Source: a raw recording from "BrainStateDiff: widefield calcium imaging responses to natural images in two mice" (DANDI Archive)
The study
Two three-month-old mice viewed 78 natural images, 80 trials of each, during widefield calcium imaging. The data were released for modelling single-trial responses to images together with the ongoing activity preceding them.

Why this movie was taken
It is one of many trial sets in that collection; its six trials were chosen at random, not for what they show. The female mouse2 is shown. Signal is population calcium, without single cells; brain area, indicator and spatial scale are not stated. Brightness is change from each trial's pre-image baseline, on one linear scale from -0.045 (black) to +0.117 (white), so baseline is a fairly dark grey. Left: a single trial. Right: mean of 7 other trials of the same image, same field and scale. Frames are 0.024 s apart; each 0.67 s trial has 20 frames before image onset and 8 from onset, so later activity is not seen. Images appear at 0.48 s (no. 45), 1.15 s (54), 1.82 s (66), 2.50 s (71), 3.17 s (58) and 3.84 s (59). Cuts at 0.67, 1.34, 2.02, 2.69 and 3.36 s are joins between trials, not in recording order. Data are preprocessed; the view may be rotated or mirrored.

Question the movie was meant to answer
Does the calcium signal change before or after each image appears, where and when, and how does a single trial compare with the mean of other trials?

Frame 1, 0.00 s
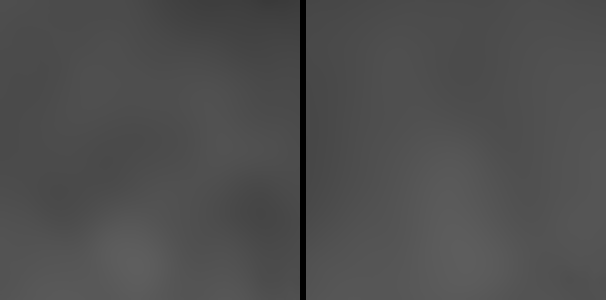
The system is a patch of mouse brain in which large populations of neurons carry a calcium indicator. When neurons fire, calcium enters through voltage-gated channels, the indicator binds it, and fluorescence rises within tens of milliseconds, then decays more slowly as calcium is pumped out. Each point pools many cell bodies, dendrites and axons, so the signal reports summed local activity, smoothed in space and time. The region is not stated; with natural images as stimuli, it is probably dorsal cortex including visual areas, where retinal input would arrive through the thalamus some tens of milliseconds after onset. The experiment asks how that evoked response rides on activity already under way, which other work links to arousal, movement and internal state.

At present the tissue is in its ongoing state, 0.48 s before image 45 appears. Most of the field lies close to baseline. In the single trial, a weakly active patch, roughly 0.01 to 0.02 above baseline, sits beside slightly quieter territory, with the lowest signal at one corner of the field. No image can have caused this pattern, so it reflects spontaneous fluctuation, perhaps with some residual haemodynamic signal or noise. The seven-trial mean is smoother but still uneven, since so few trials cannot fully cancel ongoing activity.

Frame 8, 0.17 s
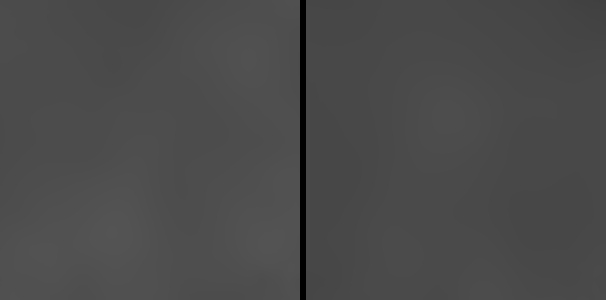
The ongoing activity is settling toward baseline, and image 45 is still about 0.3 s away. In the seven-trial mean, the broad raised zone, about 0.01 above baseline at first, fades mostly between 0.05 and 0.12 s, leaving a nearly flat field. With only seven trials, chance alignment or a slow drift is the likeliest cause. Calcium clearing from neurons active before the window opened is less likely, since means of 31 trials in this mouse show no consistent early fall. Because brightness is measured against the pre-image period, early values above zero must be balanced by lower ones later.

The single trial takes a different course: its active patch weakens and much of the tissue dips slightly below baseline by 0.05 s, returns by 0.10 s, and dips again more weakly at 0.12 to 0.14 s. The quiet corner recovers as well, ending near or just above baseline. Two dips about 0.08 s apart, nearly equal across the field, fit the blood pulse of each heartbeat better than a lull in firing; in awake mice this contaminates widefield signals at 9 to 13 Hz (PMC7758730). The mean lacks the ripple, as expected if heartbeats are not locked to the image.

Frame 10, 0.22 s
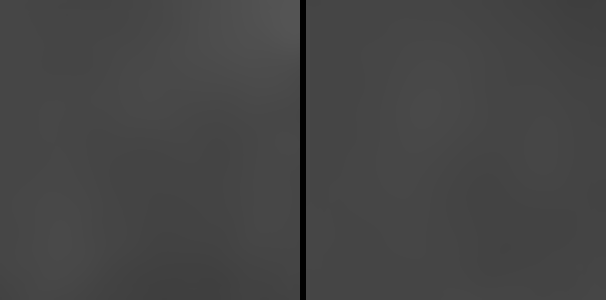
Ongoing activity in the single trial is redistributing, about 0.26 s before image 45, so the image cannot be the cause. Much of the tissue was roughly 0.005 above baseline and falls to baseline or just below, mostly in the first 0.02 s, and the two weakly active patches in the lower half fade. One corner goes the other way: a faint patch near it strengthens and shifts to the field edge over successive frames, ending about 0.01 above baseline. This could be a small spontaneous wave or a neighbouring population becoming active, but three frames cannot separate spread from independent local changes.

The broad fall is fast for calcium clearance, since many indicators take a hundred milliseconds or more to decay. It continues the weak, nearly uniform ripple of the preceding frames, so the blood pulse probably accounts for much of it. The corner rise is local, and so more likely to be neural.

The seven-trial mean stays near baseline and lacks the corner rise, which points to trial-specific fluctuation.

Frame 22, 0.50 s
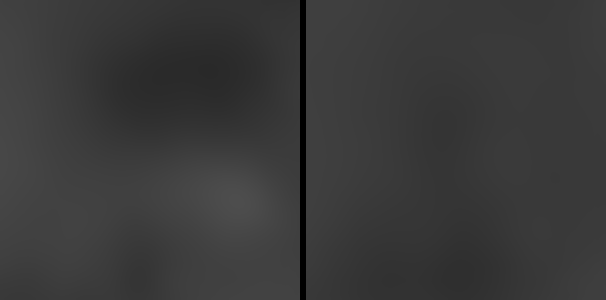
Image 45 appears at 0.48 s, but ongoing activity still seems to dominate. In the single trial, a central population dips at 0.26 to 0.31 s, recovers, then forms a weak active patch by 0.41 s, about 0.006 above baseline. By 0.46 s this patch extends sideways as a band; by 0.50 s only its far end stands out, beside a broad zone that has fallen to about 0.018 below baseline. This could be a travelling spontaneous wave or separate populations rising and falling in turn.

The deep fall comes mostly after 0.46 s, yet the zone was already dimming before onset. About 0.02 s after onset is probably too early for retinal input to reach cortex and lower calcium, and so fast a fall may include movement or residual noise.

The seven-trial mean instead sinks gradually from about 0.26 s to roughly 0.008 below baseline, lowest in a strip running to one edge. This fits the later lows expected from baseline subtraction; shared calcium decay or haemodynamic drift could underlie it.

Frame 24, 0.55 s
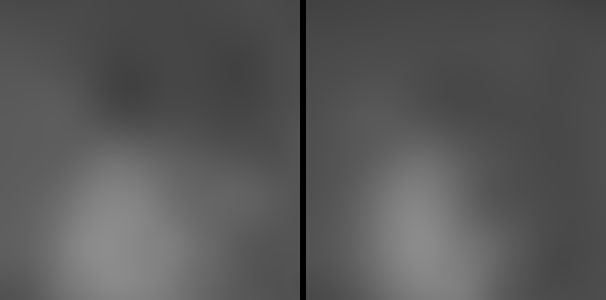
Image 45 is now driving a visual response: the same population brightens in the single trial and the seven-trial mean, which unrelated ongoing fluctuations would be unlikely to produce. The rise is visible by 0.53 s, about 0.05 s after onset, and steepens by 0.55 s, when both peaks reach roughly 0.04 above baseline. This delay suits retinal signals reaching cortex through the thalamus. Thalamic input and local recurrent excitation probably recruit many neurons, whose spikes and synaptic activity bring in calcium faster than it is cleared.

The responding zone appears in place and brightens there, extending to one edge of the field. It is probably a visual area, and its shared position suggests anatomically fixed input. Surrounding tissue rises more weakly, through broader recruitment or scattered light.

The single trial keeps its own history: its response is broader, the earlier band end survives as a shoulder, and the quiet zone remains low at 0.53 s before partly recovering. Evoked and ongoing activity therefore appear superimposed, though one trial cannot show whether they interact.

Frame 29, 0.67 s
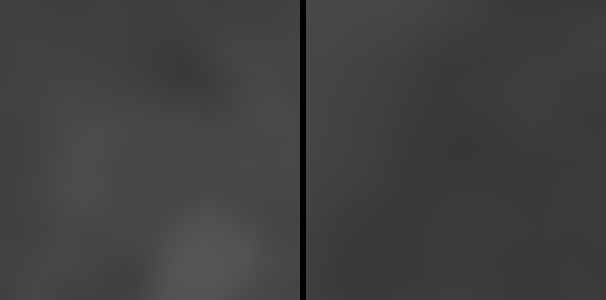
Image 45's response peaks and spreads, then the movie cuts at 0.67 s to a different trial, so that sudden darkening is not calcium decay. In the seven-trial mean, the responding population climbs to about 0.07 above baseline by 0.60 to 0.62 s, roughly 0.12 to 0.14 s after onset, then starts to fade. Surrounding tissue lags and is still about 0.02 to 0.03 above baseline at 0.65 s. This later rise suggests recruitment through corticocortical or slower thalamic pathways; scattered light alone should follow the core's timing.

The single trial peaks earlier and lower, near 0.05 at 0.58 s, and loses much of its focal response by 0.65 s, while the earlier quiet zone rises above baseline. Less recurrent drive or stronger inhibition could shorten firing, but so fast a fall probably also includes a declining ongoing component or noise.

The new trial, 0.48 s before image 54, starts near baseline, with one weak spontaneous patch in the single trial.

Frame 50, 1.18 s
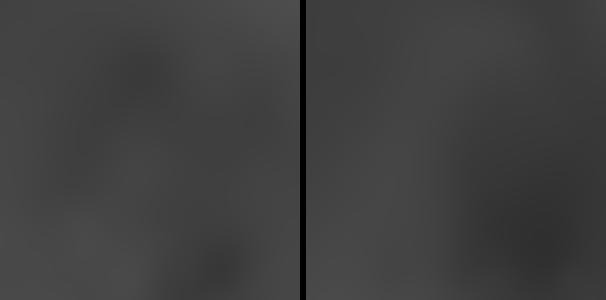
Ongoing activity dominates this interval and, unusually, swings more in the seven-trial mean than in the single trial. The mean starts slightly low, sinks to about 0.015 below baseline by 0.77 s, climbs to roughly 0.01 above by 1.01 s, then falls again. Both the rise and the later fall begin near one corner and reach tissue farther in afterwards, as a slow travelling wave of excitation followed by reduced firing would. One or two strongly fluctuating trials dominating so small an average is the likeliest source, since means of 31 trials in this mouse swing less than half as much; partial alignment to the stimulus rhythm or shared residual noise remains possible.

In the single trial, the initially active patch strengthens briefly, fades, and flickers back to about 0.01 above baseline at 0.86 to 0.89 s. Nearly the same place is about 0.01 below baseline by 1.01 s and stays mostly low. Slow calcium clearance and baseline subtraction could both contribute.

Image 54 appeared at 1.15 s, but no evoked rise is visible by 1.18 s, probably because retinal input has barely reached cortex. The mean's fall began before onset, so the image did not start it.

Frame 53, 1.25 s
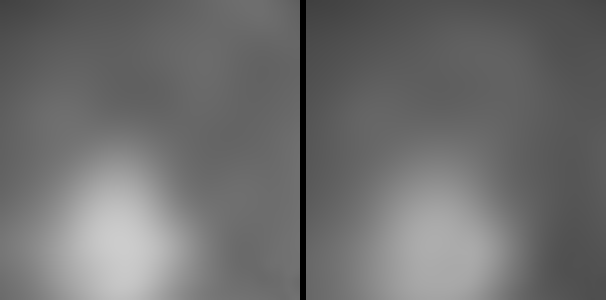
Image 54 now drives a strong response in the same population that answered image 45, supporting anatomically fixed visual input. The rise appears in both the single trial and the seven-trial mean by 1.20 s, about 0.05 s after onset, is steepest up to 1.22 s, and then slows. Thalamic drive and recurrent excitation are probably still adding calcium faster than it clears, while growing inhibition or fading input could explain the slowing.

This time the single trial is the stronger, near 0.08 above baseline against about 0.065 in the mean. The responding population started within a few thousandths of baseline in both, so a simple starting offset cannot explain most of the gap. Greater excitability, or ongoing activity rising at the same moment, could.

Surrounding tissue brightens more weakly, mostly after 1.20 s. The mean's quiet zone rises too but remains relatively low, so earlier activity still shapes the evoked pattern.

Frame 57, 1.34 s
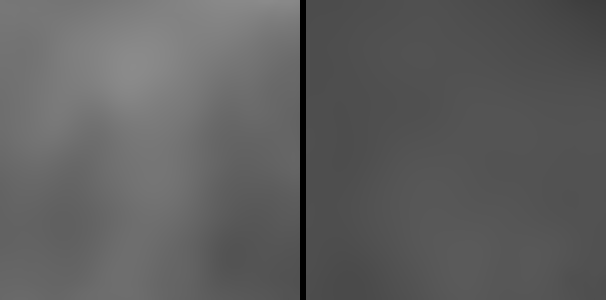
The response to image 54 reaches its peak, then the cut at 1.34 s brings in a different trial. In the seven-trial mean, the visual core peaks near 0.065 above baseline at 1.25 to 1.27 s and falls to about 0.047 by 1.32 s. The strongest activity meanwhile passes to a second focus just beside it, near 0.067 at 1.27 s and still 0.054 at 1.32 s, perhaps another retinotopic zone or a neighbouring visual area whose drive lasts longer. Farther out, a third, separate population keeps rising, to nearly 0.04. Light scattered from a fading core could not produce that, so it is probably a connected area recruited later, perhaps a higher visual area.

The single trial climbs longer and higher, to about 0.11 at 1.30 s, its maximum stays in the core, and surrounding tissue rises more broadly. Stronger recurrent recruitment in an excitable state, or coincident ongoing activity, could explain this. Image 45's single trial was weaker than its mean, so response size varies in both directions.

The next single trial, 0.48 s before image 66, starts with strong ongoing activity, up to 0.04 above baseline and mainly outside the visual core; its mean is nearly flat.

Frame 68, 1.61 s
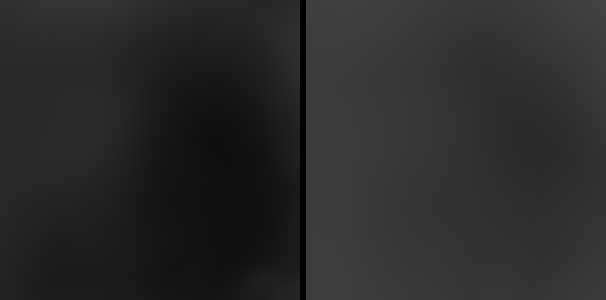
Spontaneous activity in the single trial now swings almost as widely as a visual response, although image 66 is still 0.2 s away. One population drops from about 0.02 above baseline to 0.01 below by 1.39 to 1.42 s, recovers by 1.44 s, then surges to roughly 0.04 above at 1.49 s. Meanwhile, a neighbouring active zone fades more gradually, so this is not simply a uniform brightness change. Synchronised firing and pauses probably contribute; spontaneous 3 to 5 Hz membrane-potential rhythms occur in mouse visual cortex in both low and high arousal (PMC8018737), but two swings cannot establish one.

After 1.51 s nearly the whole tissue falls, reaching about 0.035 below baseline in its deepest zone by 1.61 s. One flank leads: it is below baseline by 1.54 s while the core is still about 0.02 above. Falling activity could allow calcium to clear in that order, which a uniform movement artefact would not, though noise may exaggerate the speed.

The seven-trial mean sinks more slowly, from near baseline to about 0.018 below. Its lowest point starts on the same flank and shifts the same way between 1.56 and 1.61 s. This could be a route that quiet phases tend to follow, a residual vascular signal or chance.

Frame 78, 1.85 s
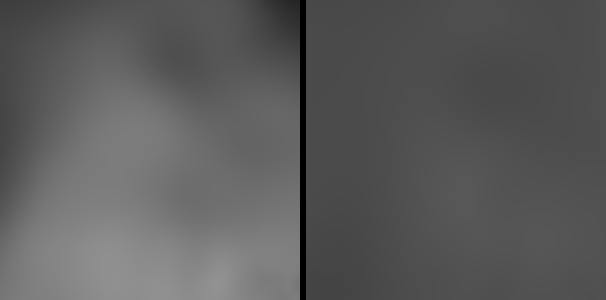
Ongoing activity in the single trial swings from deep quiet to a surge as large as image 45's response, before image 66 at 1.82 s could cause it. The tissue averages nearly 0.04 below baseline at 1.66 to 1.68 s, and about a fifth of it reaches the display floor, hiding the true minimum there. One side recovers first and peaks near 0.05 above baseline at 1.78 s, while a separate population rises across the field. By 1.85 s the first is fading and the tissue between them has filled in, but one corner stays about 0.02 below baseline. This regional order suggests synchronised silence followed by recurrent excitation spreading or passing between populations, although residual noise may exaggerate the swing.

Core troughs near 1.42 and 1.68 s, and peaks near 1.49 and 1.78 s in different regions, strengthen the case for a rhythm of about 3.5 to 4 per second, without proving it. This is far too slow for the heartbeat.

The seven-trial mean returns near baseline, with only a weak patch overlapping the surge. No evoked rise is expected yet.

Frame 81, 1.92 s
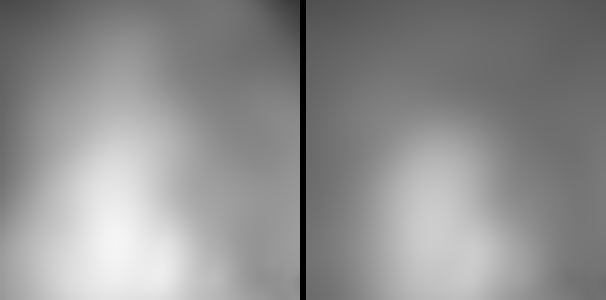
Image 66 now drives the strongest mean response so far, again in the population that answered images 45 and 54. The seven-trial mean begins rising by 1.87 s, about 0.05 s after onset, grows fastest up to 1.90 s, and reaches roughly 0.085 above baseline by 1.92 s. This image may provide stronger thalamic drive through its contrast or features, although the state of these seven trials could also matter. The second focus seen for image 54 returns beside the core and stands apart in both panels by 1.92 s, perhaps another retinotopic zone or neighbouring visual area.

The single trial climbs higher, to about 0.11, but it started near 0.045 from its spontaneous surge. Its added rise, roughly 0.065 to 0.07, is slightly below the mean's 0.075, so evoked and ongoing activity look nearly additive here. Its rise slows sooner, which could reflect growing inhibition, indicator saturation or the surge fading underneath. Its quiet corner stays below baseline, so ongoing activity still shapes the surrounding tissue.

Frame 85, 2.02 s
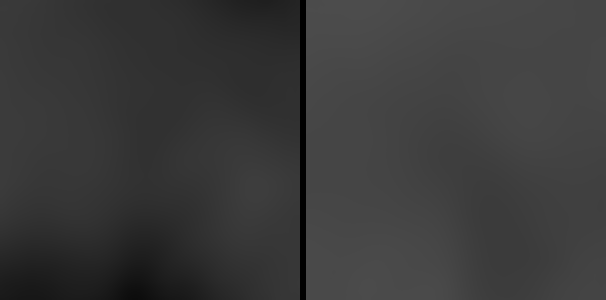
The response to image 66 peaks and begins to fade before the cut at 2.02 s. In the seven-trial mean, the visual core reaches about 0.09 above baseline at 1.94 s, 0.12 s after onset, then declines slowly as calcium clearance overtakes entry. The second focus fades slightly faster, so its drive probably ended sooner, while some tissue beyond it is still brightening, consistent with later recruitment.

The single trial is larger and appears to peak later: its core passes the display maximum by 1.94 s, the saturated zone widens at 1.97 s, and then shrinks. This weakens my earlier suggestion that indicator saturation was limiting its rise. Its strongest activity also moves from near the field edge farther into the core. The mean shifts the same way without any earlier surge, so recurrent spread or slightly staggered thalamic input explains the shift better than unequal fading of that surge. The clipped peak prevents a further test of additivity.

The next trial, 0.48 s before image 71, starts quiet: the single trial is broadly below baseline, down to about 0.035 below at one edge, while its mean is nearly flat.

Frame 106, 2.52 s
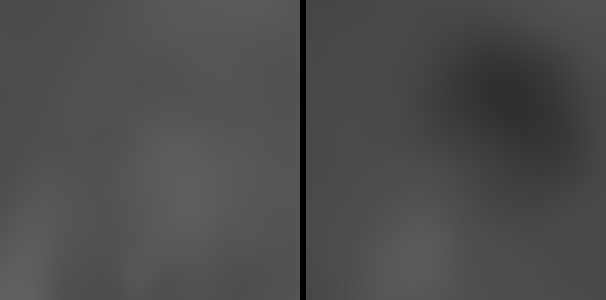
Ongoing activity in the single trial switches from a long quiet phase to a broad active one before image 71 appears at 2.50 s. The tissue averages about 0.01 to 0.016 below baseline at first, relaxes to 0.004 to 0.008 below by 2.16 to 2.28 s, and the deep low at the field edge has gone by 2.11 s. Between 2.28 and 2.40 s nearly the whole field rises by about 0.025, to 0.018 above baseline, suggesting that many populations resumed firing together, perhaps through a change in arousal or shared recurrent and thalamic drive. The field then settles, leaving a central focus near 0.02 at 2.45 s that is weakening by 2.52 s. This single step shows no clear 3.5-per-second rhythm, so that pattern may belong only to the previous trial.

The seven-trial mean does not share the switch. One population beyond the visual core declines in two steps from about 2.28 s, pausing near 0.009 below baseline at 2.40 to 2.45 s, to roughly 0.015 below. The core itself rises weakly, reaching about 0.012 by 2.52 s. Both trends start before onset, so they reflect ongoing activity or residual vascular signal, and no evoked rise is visible yet.

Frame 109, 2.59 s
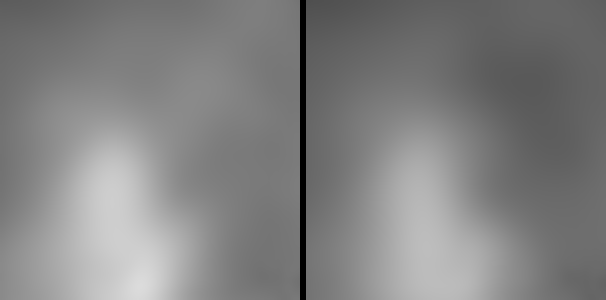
Image 71 now recruits the same visual core as the earlier images, making the anatomical origin of this response more secure. Both panels begin to rise by 2.54 s, about 0.045 s after onset, and a second focus beside the core appears by 2.57 s, as it did for image 66. Its return suggests a stable visual subdivision or neighbouring area.

The single trial starts slightly below the mean in the core but overtakes it after 2.57 s. By 2.59 s it reaches about 0.085 to 0.095 above baseline, brightest near the second focus, against roughly 0.073 in the mean, whose rise is already slowing. Stronger recurrent recruitment in the active state is possible, as is a coincident spontaneous rise. The earlier central focus lies beside the core, so it did not simply grow into the response.

The mean's quiet zone stays low until 2.54 s, then rises to about 0.01 above baseline by 2.59 s. This lag suggests later, broader recruitment, although shared noise may contribute.

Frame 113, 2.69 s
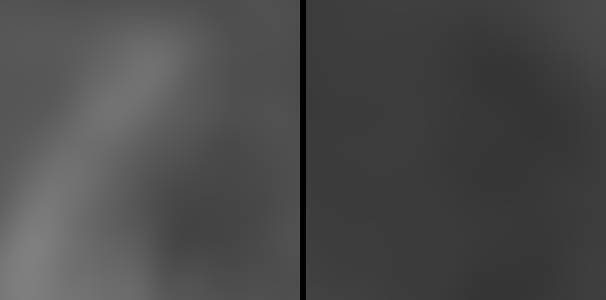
The response to image 71 peaks and starts to fade, then the cut at 2.69 s brings in another trial. In the seven-trial mean, the visual core and second focus peak near 0.08 above baseline at 2.62 s, 0.12 s after onset. Tissue beyond the core keeps rising to about 0.05 by 2.66 s, so late recruitment recurs as it did for images 54 and 66.

The single trial peaks later, at 2.64 s, with both sites passing the display maximum, and an arm of connected tissue beyond the core reaches about 0.065. Its surroundings exceed the mean by roughly 0.02, but its core by at least 0.04. A uniform added rise therefore cannot explain the gap, and the near-additivity suggested for image 66 does not extend easily to this trial. Stronger recurrent amplification in the active state is plausible, though a local spontaneous burst remains possible.

The next trial, 0.48 s before image 58, begins with a spontaneously active band, up to about 0.035 above baseline, crossing tissue beside and beyond the core; its mean is slightly low and nearly flat.

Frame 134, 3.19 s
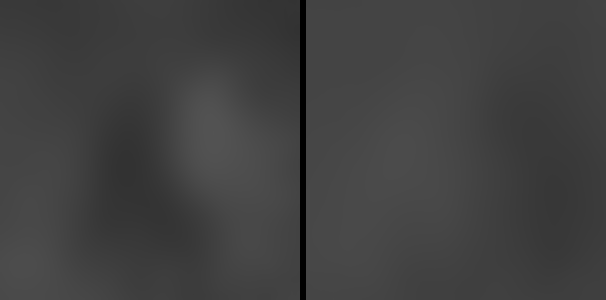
Ongoing activity in the single trial swings through a strong quiet-active-quiet cycle before image 58 appears at 3.17 s. The initial active band is gone by 2.78 s, when a central population lies about 0.03 below baseline. By 2.86 s one neighbouring population has recovered while the far edge remains deeply quiet; by 2.93 s nearly the whole tissue is active, up to about 0.045 above baseline. Most of it is quiet again by 3.02 s and sinks to a second, shallower trough, up to 0.02 below baseline, at 3.07 to 3.10 s. That edge, late to rise, is also late to fall, as expected if alternating recurrent excitation and reduced firing travel across the tissue. Residual noise could still exaggerate such fast falls.

The two troughs are about 0.27 s apart, almost the spacing in image 66's trial, which suggests a rhythm near 3.7 per second that is not confined to that trial, as I had suggested. It is damping: the second trough is weaker, and the recovery after it stays slight up to onset. A weak focus seen by 3.12 s strengthens by 3.19 s, too early to attribute to the image.

The seven-trial mean stays within about 0.01 of baseline, so these swings are largely trial-specific.

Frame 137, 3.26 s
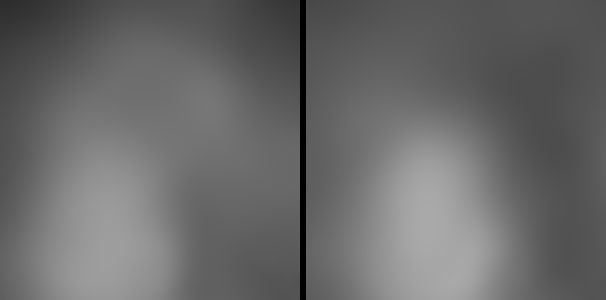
Image 58 now drives the visual core again. Both panels start rising by 3.22 s, about 0.05 s after onset, and climb fastest up to 3.24 s. In the mean, the second focus emerges as a shoulder by 3.24 to 3.26 s, so this subdivision recurs for a fourth image, after 54, 66 and 71.

By 3.26 s the core reaches about 0.053 above baseline in the single trial and 0.062 in the mean. The single trial started near 0.01 below baseline and the mean near zero, so their rises are similar. Evoked input seems roughly added to ongoing activity here, as for image 66 but not image 71. The single trial's response is also displaced away from its earlier quiet strip, as expected if reduced local activity lowers one flank.

Trial-specific activity continues outside the core: the spontaneous focus strengthens to nearly 0.03, where the mean stays near baseline, while one far corner becomes quieter. Surround suppression could contribute to that fall, but the mean lacks it, so ongoing fluctuation is likelier.

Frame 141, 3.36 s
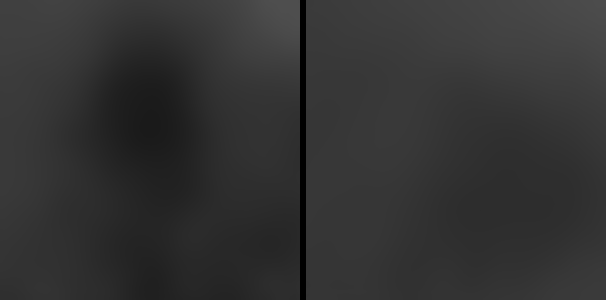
The response to image 58 peaks and starts to fade, then the cut at 3.36 s brings in a different trial. In the seven-trial mean, the visual core reaches about 0.07 above baseline at 3.29 to 3.31 s, 0.12 to 0.14 s after onset, matching the timing of earlier images, and slips to about 0.062 by 3.34 s as clearance overtakes calcium entry.

In the single trial, activity redistributes. The core peaks near 0.063 at 3.31 s, now closer to where the mean is strongest, so the low flank has caught up. Its outer part then drops to about 0.03 by 3.34 s, while the spontaneous focus grows into a broad arc near 0.05 that joins the core and fades little. The mean is only about 0.02 there, so ongoing activity, perhaps boosted by input from the core, probably dominates. Simple addition explains the core's height better than this uneven fading.

The next trial, 0.48 s before image 59, starts quiet: one population lies about 0.03 below baseline, and its mean is also slightly low.

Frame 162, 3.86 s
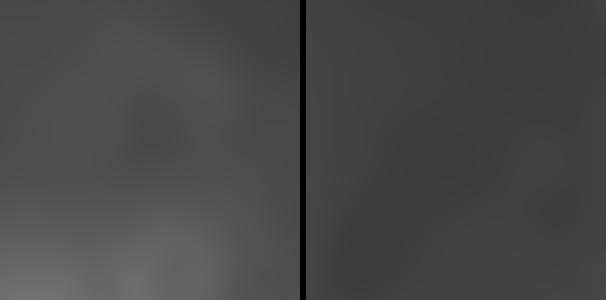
Ongoing activity in the single trial moves from deep quiet to a broad active phase before image 59 appears at 3.84 s. Its quietest population recovers to baseline by 3.53 s, while a neighbour stays about 0.014 below until roughly 3.55 s. That late-recovering population then leads the next rise, reaching about 0.012 above baseline at 3.70 s. By 3.79 s nearly the whole tissue is active, with foci near 0.025. Recurrent excitation may recruit neighbouring populations, although common drive could produce the same order. An edge corner follows its own course: above baseline at 3.53 s, it dips to about 0.014 below at 3.65 s, peaks last, at 3.82 s, and remains active at 3.86 s when the centre is back near baseline. Late rise with late fall recurs from image 58's trial, supporting regional delays; this slower recovery shows no clear 4-per-second rhythm.

The seven-trial mean also swings, from about 0.015 below baseline to 0.01 above by 3.70 s, then slightly below again. Its earlier peak suggests partly shared slow activity, not the same event. No evoked rise is visible or expected yet.

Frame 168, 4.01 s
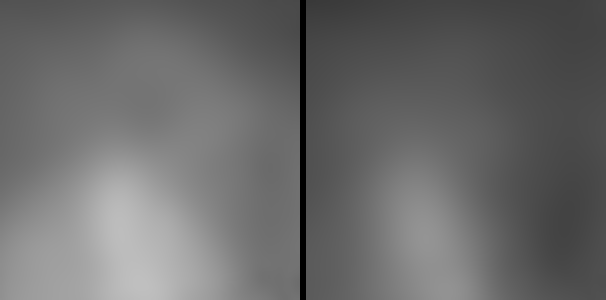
Image 59 drives the visual core in the last trial. Both panels rise by 3.89 s, 0.05 s after onset, and peak at 3.96 s, matching the delay seen for the other images. Activity starts near the field edge and extends inward, and by 4.01 s the inner part stands out as the edge part fades. The mean shares this order, and the means for images 66, 71 and 58 also shifted inward, so this progression belongs to the evoked response and does not need a spontaneous surge. Recurrent spread or slightly staggered thalamic input could produce it.

The single trial reaches about 0.10 above baseline, the mean 0.065. It started roughly 0.02 higher, yet its added rise is still larger. Its surroundings also climb, to about 0.03 at 3.98 s against roughly 0.01 in the mean, so a broad coincident or state-amplified rise could explain much of the excess. The already active corner reaches about 0.06 and fades less than the core, again trial-specific.

Across six images, evoked timing and place are stable, while ongoing activity reshapes size and surroundings, sometimes nearly additively.

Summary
Calcium enters neurons as they fire, so this signal reports the pooled activity of local populations, probably in dorsal cortex that includes visual areas. Before each image, ongoing activity kept changing: weak at first (0.00 to 0.46 s), then with wide swings before image 66 (1.39 to 1.82 s) and image 58 (2.69 to 3.10 s), and slower quiet-to-active shifts before images 71 and 59. A faint, field-wide ripple at about 12 per second in most single trials is probably the heartbeat, not firing. The seven-trial means mostly stayed within about 0.02 of baseline.

About 0.05 s after every onset, one visual core brightened, probably through thalamic input and local recurrent excitation. Means peaked at 0.065 to 0.09 above baseline, 0.12 to 0.14 s after onset, then began to fade as clearance overtook calcium entry. Tissue beyond the core often rose later, suggesting recruitment of connected populations. Single-trial peaks ranged from about 0.05 (image 45) to beyond the display maximum (images 66 and 71). Full decay was not recorded.

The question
Partly answered. The signal changes both before and after onset. Pre-image changes are widespread and mostly trial-specific: at 1.85 s, too early for a response to image 66, the single trial is broadly active while its mean is near baseline. Post-image changes are reproducible, rising at 0.53, 1.20, 1.87, 2.54, 3.22 and 3.89 s in the same core in both panels. Single trials were weaker than their means for images 45 and 58, and stronger for 54, 66, 71 and 59, with different surroundings (4.01 s). Across 18 single trials of this mouse, from this and two sister recordings, a core that started higher than its mean tended to peak higher by a similar amount (slope 0.86, standard error 0.38; r = 0.49), in line with the additive interaction reported elsewhere (PMC6510533). Most of the variation stays unexplained, the trend is weak without this recording, and neither cause nor brain area is resolved.

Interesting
1. Quiet and active phases alternated roughly 3.5 to 4 times per second before images 66 and 58 (troughs 0.26 to 0.27 s apart), with some regions rising and falling late. This could be a travelling form of the spontaneous 3 to 5 Hz rhythm known in mouse visual cortex, which is not confined to low arousal (PMC8018737). These were the widest pre-image swings among the 18 single trials. Confidence is low to moderate, since each trial shows only about two cycles. Longer recordings with pupil, running and calcium-independent control signals, plus electrodes, would test it.

2. The evoked response has inner structure: a second focus recurred (images 54, 66, 71, 58), and the mean responses to images 66, 71, 58 and 59 moved inward from the field edge. This could reflect neighbouring visual areas or staggered retinotopic input. Confidence is moderate to high for the structure, since inward movement recurs in most means of two other recordings of this mouse, and low for its cause. Retinotopic mapping, then silencing the early zone, would separate the two.

3. Image 71's single trial exceeded its mean more in the core than around it, whereas images 66 and 58 looked nearly additive. An active state may sometimes amplify visual input: another trial of image 71 in this mouse, whose core started near its mean, rose about a quarter less than its mean. Confidence is low. Relating pre-image activity to response size across all 80 trials, with matched no-image periods, would test this.

